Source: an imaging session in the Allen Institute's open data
# Familiar pictures excite a running mouse's visual cortex and hold down its background activity at rest

A picture flashed on a screen ought to raise activity in the visual cortex. In this mouse, looking at eight pictures it knew well, that was clearly so for the tissue as a whole only while it ran. When it stood still, a few cells went on answering, but the stream of flashes held the surrounding tissue below the level it reached on a blank screen, and leaving out one flash let activity climb back. What looks like a response to a missing picture may here be mostly recovery from the pictures that came before.

The single cells held a second surprise. About a third of those that responded waited until their picture had gone, and most of these late cells did not tire with repetition as the early ones did. The circuit could thus describe a picture twice, once while it was visible and again, more faintly, in the gap that followed.

## The circuit and the experiment

Excitatory neurons in layer 2/3 of primary visual cortex receive input from layer 4, from each other and from higher areas, and send their output on to the rest of the visual cortex. Three main kinds of inhibitory cell control them. Parvalbumin cells inhibit the cell body, somatostatin cells inhibit the dendrites, and VIP cells inhibit mainly the somatostatin cells. None of these interneurons was recorded, so every statement about them below is borrowed or guessed.

The Allen Institute imaged one plane, 175 micrometres deep, for 75 minutes in a 108-day-old male mouse whose excitatory neurons made the calcium indicator GCaMP6f. The plane held 125 active profiles, called cells here. Only 41 had the round, compact outline of a cell body, and some of the others are probably dendrites. Between them lies the neuropil, a mesh of axons and dendrites whose glow reports the pooled activity of many excitatory neurons. Signals are given as percentage changes in fluorescence, which a bright background makes look small, and a transient means one clear burst of calcium in one cell.

The mouse had been trained to lick when a picture changed and had seen these pictures in 15 earlier sessions. This was its first passive session, with the spout withdrawn and no reward. For an hour, pictures appeared for 250 ms with 500 ms of grey between them. Each repeated about a dozen times before another replaced it, giving 363 changes, and 206 flashes were omitted. Five minutes of grey came before and after, followed by ten showings of a 30-second film. The mouse ran during 63% of the flashes, typically at 35 cm/s, and stood still during 30%. A trace of screen light reached the microscope, shifting the raw signal by up to about 1% while a picture was on. It confirms that picture and imaging times agree to about one frame, 32 ms.

## 1. A few cells dominate the response to each picture

Thirty-seven of the 125 cells gave a repeatable response of at least 2% to some picture, and about twice as many reached 1%. None reached 2% when the timing was scrambled. Of the 37, twenty-five answered just one picture, ten answered two, and two answered three. Six cells supplied 56% of their summed response, and in an average flash and its gap only 1.3 cells in the whole field produced a transient.

The field was nevertheless informative. The population identified the picture on 74% of single, held-out flashes, against a chance level of 12.5%. The six strongest cells reached 50% alone, and the rest reached 64% without them. Some of that weak signal may come from surrounding fibres, because the neuropil alone reached 73%, whereas the cells' clear calcium events gave 54%.

Sparse, selective responses are the known state of these neurons after long training (Garrett and colleagues, eLife, 2020). The probable cause is strong inhibition, which lets a neuron fire only when a picture fits its inputs unusually well.

## 2. A third of the responsive cells answer in the gap

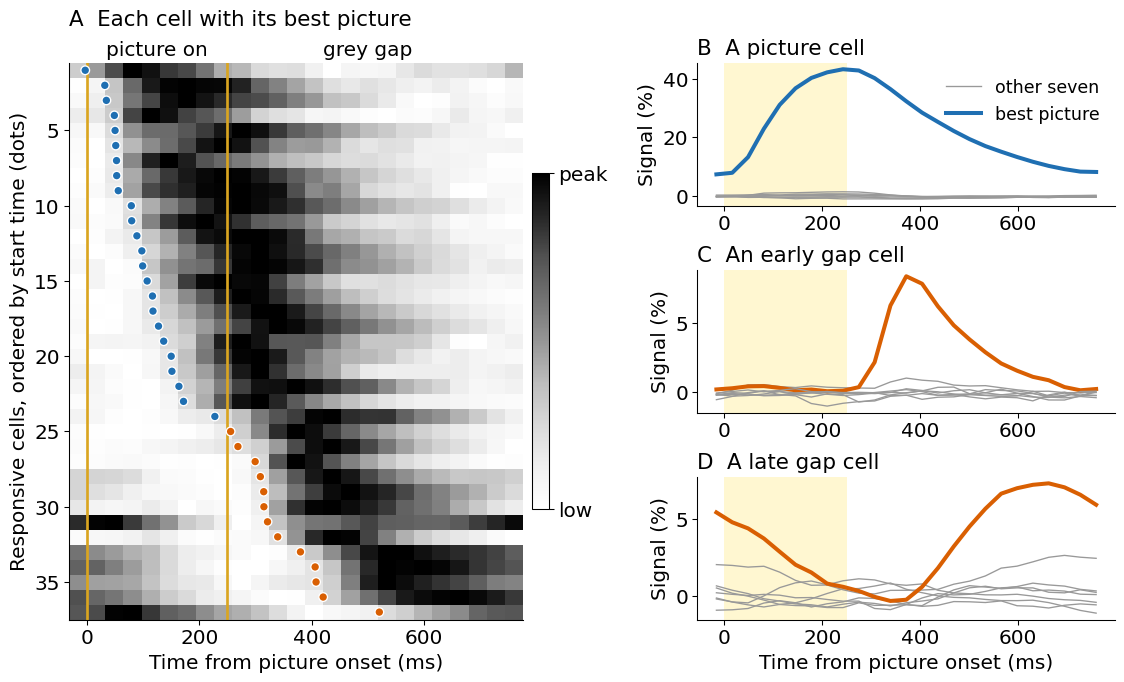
The cells took turns across the cycle. Twenty-four, here called picture cells, began to respond while the picture was on, with a median start of about 90 ms (the very earliest starts are too early to be true visual delays). The other 13, the gap cells, began after it had gone. Eight of them started within 90 ms of its disappearance, and five waited until 130 to 270 ms after it. Each cell kept its place in this order: start times from separate halves of the trials typically differed by only 16 ms.

Gap cells were not simply reporting that the screen had turned grey. Most were selective, and between them they preferred six of the eight pictures. Their activity in the gap identified the vanished picture 33% of the time. Nor were they echoing the neuropil, which in most cases was flat or falling as they rose.

A cell that fires just before each flash might be predicting it. Most gap cells fail that test, because they needed a real picture beforehand. When the flash was omitted, the median gap cell gave only 5% of its usual response. Two were exceptions and became more active.

Only four of the 13 had the outline of a cell body, so much of the gap signal may come from dendrites. Four irregular profiles preferred the same picture and waxed and waned together from flash to flash, with correlations of 0.6 to 0.8. They may be a tight ensemble or branches of one neuron. With these counted as one, gap cells make up 10 of 34 responders.

Most early gap responses have the timing of ordinary responses to the removal of contrast, probably inherited from the retina and thalamus. The late ones seem too slow for that alone, and a rebound from inhibition is one guess. Very brief flashes are known to evoke a second, stimulus-selective depolarisation in mouse layer 2/3, starting about 400 ms later (Funayama and colleagues, PLoS Biology, 2015). That rebound was not evident after flashes longer than 200 ms, however, so these 250 ms pictures may engage something different.

## 3. Repetition weakens picture cells and spares most gap cells

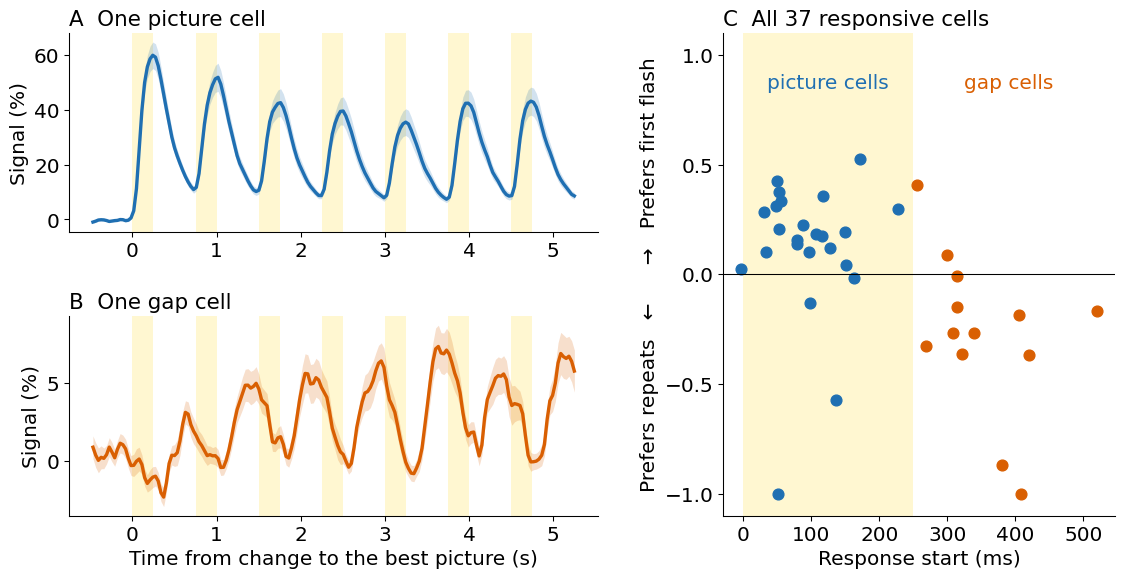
The first flash of a new picture evoked 1.6 times as many transients as a late repeat. This is the standard change response, and it needed no reward. It came mainly from the early part of the cycle. Twenty of the 24 picture cells responded more to the first flash than to flashes five to ten, by a median factor of 1.4. Most of the decline was over by the second flash.

Gap cells leaned the other way. Eleven of the 13 responded less after the first flash than after later ones, with a median ratio of 0.6. The strongest gap cell did the opposite, giving more than twice as much after the first flash. Summed over each group, the ratio was therefore 1.0 for gap cells, against 1.7 for picture cells. The groups differed in the same direction in both halves of the hour and during running, but not detectably at rest. The contrast also rests on few cells. With the four linked ones counted as one, it was clear among responses above 3% (p = 0.01) and faded as weaker responders were included.

That gap cells actually grow is less certain still. When cells were chosen on half the trials and measured on the rest, the ratios were 1.5 and 0.7, but gap cells chosen by their first flashes showed no growth. Counting only their large calcium events gave 0.9, indistinguishable from no change. The safe conclusion is that repetition weakens the response to the picture and leaves the gap response roughly intact.

Depression of the incoming synapses would explain the picture cells. Other work shows that layer 2/3 contains both depressing and sensitising neurons, with the outcome set by the balance of parvalbumin and somatostatin input (Heintz and colleagues, Nature Communications, 2022). This session hints that a cell's timing may predict which way it goes. One guess is that the strong first response recruits inhibition that outlasts the picture, and that some gap cells emerge as this inhibition fades over repeats.

## 4. Running strengthens the code, and pupil size does not explain it

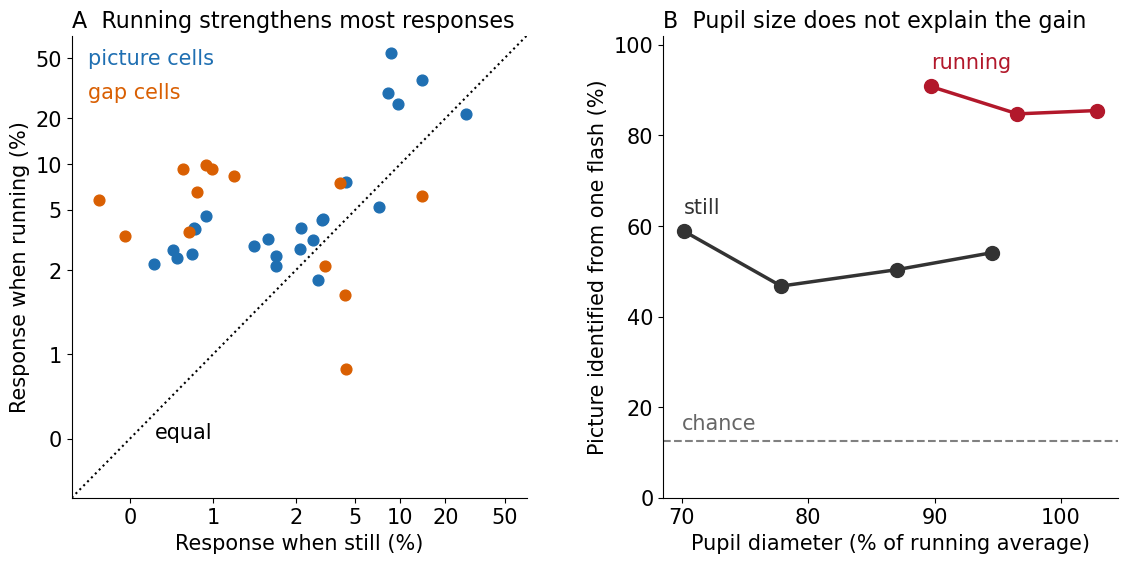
Thirty of the 37 responsive cells answered more strongly during running. At rest, the median cell kept only 39% of its running response. The effect was far from a uniform change in gain. Eight gap cells, including the four linked ones, fell to a fifth of their running response or less, while four others were at least as strong at rest. Stopping therefore changes which cells represent the gap.

The population identified the picture on 85% of flashes during running and 50% during stillness. A readout fitted to stillness alone managed only 54%, so the resting code was poorer as well as different. The advantage of running appeared in every third of the hour. It remained with the eye open and pointing the same way (87% against 51%) and at similar pupil sizes (85% against 54%). Within either state, a wider pupil brought no improvement. The pupil is a slow gauge, however, and a faster form of arousal tied to movement remains possible.

Running is known to weaken the suppression that large stimuli exert on neurons in this area (Ayaz and colleagues, Current Biology, 2013). Pictures that fill the screen should engage that suppression strongly, and its relief is one probable source of the gain. The usual account has VIP cells silencing somatostatin cells, but it is incomplete, since both types can become more active during running (Pakan and colleagues, eLife, 2016).

## 5. At rest, the pictures hold the tissue down

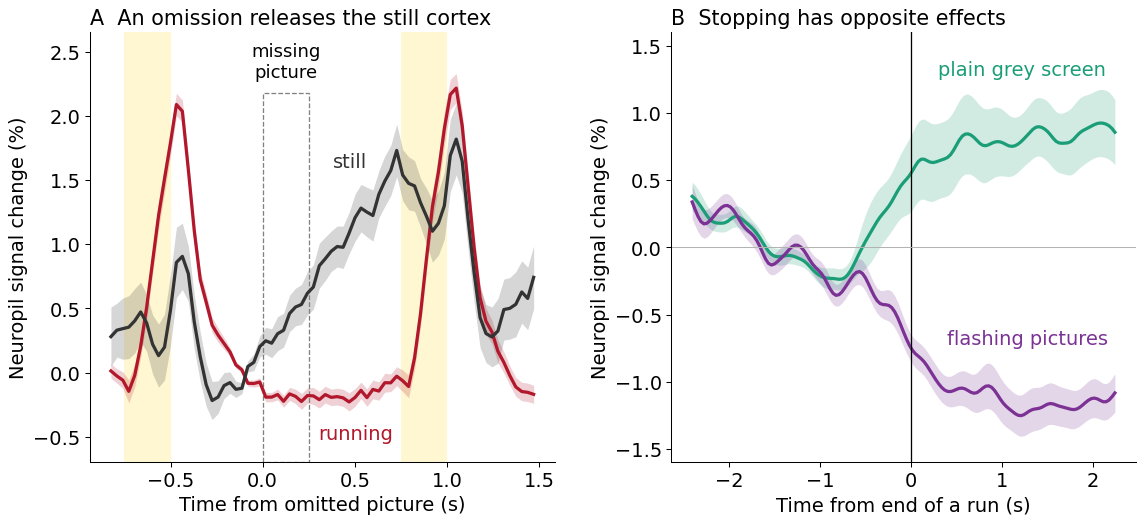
The neuropil shows what happens to the circuit as a whole. During running, a repeated picture raised it by 1.9%, measured just after the screen had returned to grey. At rest, the average picture raised it by only 0.4% and then pushed it 0.4% below its starting level. In the still mouse, the neuropil was 1.8% dimmer during the last ten minutes of pictures than during the grey screen that followed. In the running mouse, the two averages were the same. Over the same periods, the cells' transients were twice as frequent with pictures as on grey during running, and about a quarter rarer at rest.

The ends of runs show this within seconds (right panel). When the mouse stopped during the pictures, the neuropil fell by 1.2%, dropping at 73 of 86 stops. When it stopped in front of plain grey, the neuropil rose by 0.8%, climbing at 20 of 24 stops. Slowing, pupil constriction and brain movement were similar in the two cases, so they are unlikely to explain the opposite signs. The fall was also present between flashes, when the screen was equally grey in both conditions.

Two results limit this reading. The rise on grey came from the closing grey period and was absent in the six stops before the pictures began, so it may depend on the hour of stimulation. And although the cells' calcium events showed the same reversal, their mean signal fell little or not at all once the neuropil was subtracted. The evidence for suppression rests mainly on the pooled tissue.

The change of state began before the run did. Across 82 starts during the pictures, the neuropil was already up by 0.75% in the last 0.3 seconds before the wheel turned, and it reached 2.5% about half a second into the run. No such lead appeared in 22 starts on grey, and only one cell rose reliably in advance. The brain was already shifting slightly, so the mouse was probably adjusting its posture. It shifted on grey too, however, and the dependence on pictures suggests suppression being lifted as the animal prepares to run.

The probable mechanism is that the resting cortex generates ongoing activity of its own, and each familiar picture recruits enough inhibition to interrupt it. Running would quiet that ongoing activity and tip the effect of each flash towards excitation.

## 6. At rest, activity climbs back through an omission

When a flash was omitted and the mouse was still, the neuropil climbed steadily through the empty interval (left panel above). It averaged 1.2% above its previous level and rose on 40 of 48 occasions. During 115 omissions in the running mouse, it stayed flat, changing by −0.2%. The resting climb did not reflect the start of a run, because it was as large when the mouse stayed still for two more seconds.

Nothing marked the moment at which the picture was due. At rest, the neuropil was already rising at 2.0% per second late in ordinary gaps, and it continued at 2.1% per second through an omission. By the next flash it had regained about as much as separates the picture period from plain grey. Recovery from suppression is the simplest account and needs no prediction, although steadily building anticipation would look much the same. VIP cells are known to ramp through the gaps and omissions between familiar pictures (Garrett and colleagues, eLife, 2020), and could drive such a climb by lifting inhibition.

Few cells took part. Four of the 125 rose reliably during omissions, and only two by more than 2%. Unlike the neuropil, these two rose during running as well. They were among the cells that brightened most when the pictures finally gave way to continuous grey. They behave like cells that prefer a blank screen.

The mouse nevertheless reacted. About a second after an omission it had slowed by 3.8 cm/s more than after an ordinary flash. It also braked briefly at picture changes, by 2.3 cm/s, although nothing was at stake. So the running animal responded to omissions that, in this patch of cortex, amounted to little more than a missing flash response.

Electrical recordings in the same task likewise found uninterrupted ramps in visual cortex, with abrupt omission responses in regions such as the hippocampus (Nitzan and Buzsáki, Science Advances, 2025). That study found its response types preserved across running speeds. The strong dependence on stillness here may belong to the pooled superficial neuropil, or to this animal.

## 7. Grey screen and film bring out other cells

The cells that dominated the pictures were nearly silent without them. The six strongest responders produced 2,219 transients during the hour and 13 in almost ten minutes of grey, a fall from about six per minute each to 0.2. Six other cells supplied 46% of the transients on grey, while 50 cells produced none. Two of the three most active were late gap cells, which fits the idea that pictures restrain them and gaps release them.

Spontaneous activity did not visibly rehearse the pictures. Cells that shared a favourite picture were essentially uncorrelated on grey (0.01). Pairs that fluctuated together on grey did tend to share their trial-to-trial fluctuations during the pictures (a correlation of 0.22 across pairs), but similarity of picture preference was unrelated (0.03). What the two conditions have in common is probably shared background input.

Many cells that ignored the pictures could still see. The film drove repeatable responses above 5% in 37 cells, where about three would pass by chance. Only 14 of them were among the picture responders, close to the 11 expected from unrelated sets. Five of the six strongest picture responders missed this mark.

The film's first showing, with 116 transients from 60 cells, shared with the start of the pictures the highest activity of the session. Showings three to ten averaged 47 transients from 32 cells. The mouse ran at the same average speed on the first and last showings, with a similar pupil, so the decline probably reflects adaptation to the film. Much of this circuit's silence thus depends on what it is shown and how recently it has seen it.

## What this one session suggests

In this patch of cortex, a familiar picture excites a handful of selective cells and often leaves a selective echo in the gap. Repetition weakens the first response and largely spares the echo. The surrounding tissue is driven by each flash during running and held down at rest. These are observations from one plane in one mouse. With no novel pictures and no rewarded task for comparison, they cannot show that learning produced any of this. The proposed role of inhibition does make a testable prediction: local inhibition should outlast each flash at rest, and weakening it should remove both the suppression and the climb during omissions.

